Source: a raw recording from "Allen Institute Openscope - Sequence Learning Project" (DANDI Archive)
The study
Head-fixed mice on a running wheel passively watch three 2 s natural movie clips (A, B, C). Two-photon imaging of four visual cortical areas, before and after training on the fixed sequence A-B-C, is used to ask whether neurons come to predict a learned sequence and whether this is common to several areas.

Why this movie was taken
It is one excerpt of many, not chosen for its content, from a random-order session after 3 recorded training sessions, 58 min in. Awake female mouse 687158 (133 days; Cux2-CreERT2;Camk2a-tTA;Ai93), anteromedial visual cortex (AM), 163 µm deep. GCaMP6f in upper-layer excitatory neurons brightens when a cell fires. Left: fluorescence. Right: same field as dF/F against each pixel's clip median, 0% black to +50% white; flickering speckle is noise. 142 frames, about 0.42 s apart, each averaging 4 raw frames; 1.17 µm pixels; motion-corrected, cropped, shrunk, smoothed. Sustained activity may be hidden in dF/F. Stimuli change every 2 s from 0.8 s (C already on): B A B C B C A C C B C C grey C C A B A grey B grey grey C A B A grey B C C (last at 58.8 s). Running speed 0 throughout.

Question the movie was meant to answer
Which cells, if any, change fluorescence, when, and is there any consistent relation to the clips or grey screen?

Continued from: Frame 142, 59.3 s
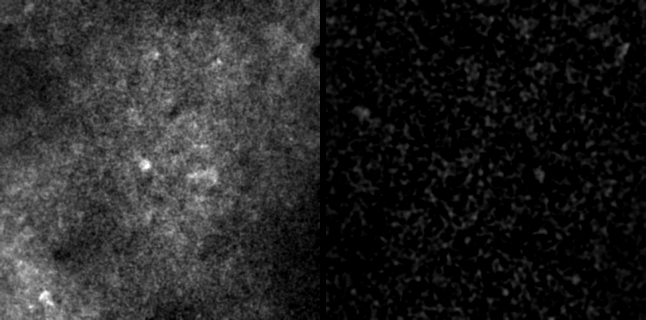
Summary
Layer 2/3 pyramidal neurons in AM combine input from primary visual cortex, neighbouring cells and other areas. When they fire, calcium entry brightens GCaMP6f, and the cells then clear the calcium. Firing here was sparse, with different neurons taking brief turns. Loose groups appeared around 6.3 s, with a brief field-wide rise, and, as three strong cells, at 11.8 s.

A mid-height neuron on the corner group's side jumped from baseline at 16.4 s and fired in separate bouts, peaking at 16.4, 18.5, 19.8, 23.1, 29 to 31, 36.6 and 57 to 58.5 s, with smaller ones between. A second neuron, beside the steadily bright central cell, filled its dendritic tree with calcium at 29.9, 31.6, 42.9 and 45.9 s, and at about a third of that strength from 49.2 to 50.1 s. Each time it filled strongly, its branches lost more than four fifths of their signal within a frame while its soma stayed bright, probably reflecting faster clearance in thin dendrites. The surrounding tissue showed no focus shift at those moments. By 59.3 s the network was almost silent.

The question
Partly. The movie shows clearly which cells changed and when, but no consistent relation to any clip or to grey. The arbor neuron had large events in C (29.9, 45.9 s), A (31.6 s) and grey (42.9 s), and a weaker one in B (49.2 s), while most Cs left it quiet. The mid-height neuron was active in all six Cs from 14.8 to 30.8 s, often near their start, and again at 57.2 s. However, six of the eight clips in that stretch were C, so a slow active state could give the same pattern. It was also bright in B (19.8 s) and A (31.1, 36.6 s), and quiet or nearly so in the Cs from 6.8, 10.8 and 44.8 s. An upper-edge cell fired 0.8 to 1.6 s into three of six As (14.3, 31.6, 48.4 s), but also in B (39.5 s) and just into grey (53.0 s); an upper-margin cell fired late in only two As (4.6, 52 s). The three cells active in C at 11.8 s were near baseline at 16.0 and 23.6 s. Of 95 active spots, 7 showed a nominal clip preference where about 5 would be expected by chance. Random order and few repeats leave sequence prediction untested.

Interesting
1. The arbor neuron repeatedly lit largely the same branches, including during grey (42.9 s). This could reflect spike bursts invading the dendrites, perhaps with dendritic spikes that support plasticity. I am confident that the events and the branches-before-soma decay recur, but unsure of their mechanism. Faster imaging of soma and branches with a structural red label, combined with intracellular recording or local NMDA-receptor block, would test it.

2. The mid-height neuron, silent until 15.5 s, fired in repeated bouts, often 1 s or less apart, until about 32 s, then rested for most of the remaining clip. Slow recurrent drive or internal state could cause such an episode, or the C clips that dominated that period could. My confidence in the bouts is high and in their cause low. Pupil tracking and the same cell's responses to all C repeats over the whole session would separate these.

3. The central bright neuron stayed bright with little dF/F change. It could have high resting indicator, raised calcium or steady firing, and I cannot tell which. Cell-attached recording, or a calcium-insensitive reference label with lifetime or ratiometric calcium imaging, could separate these.

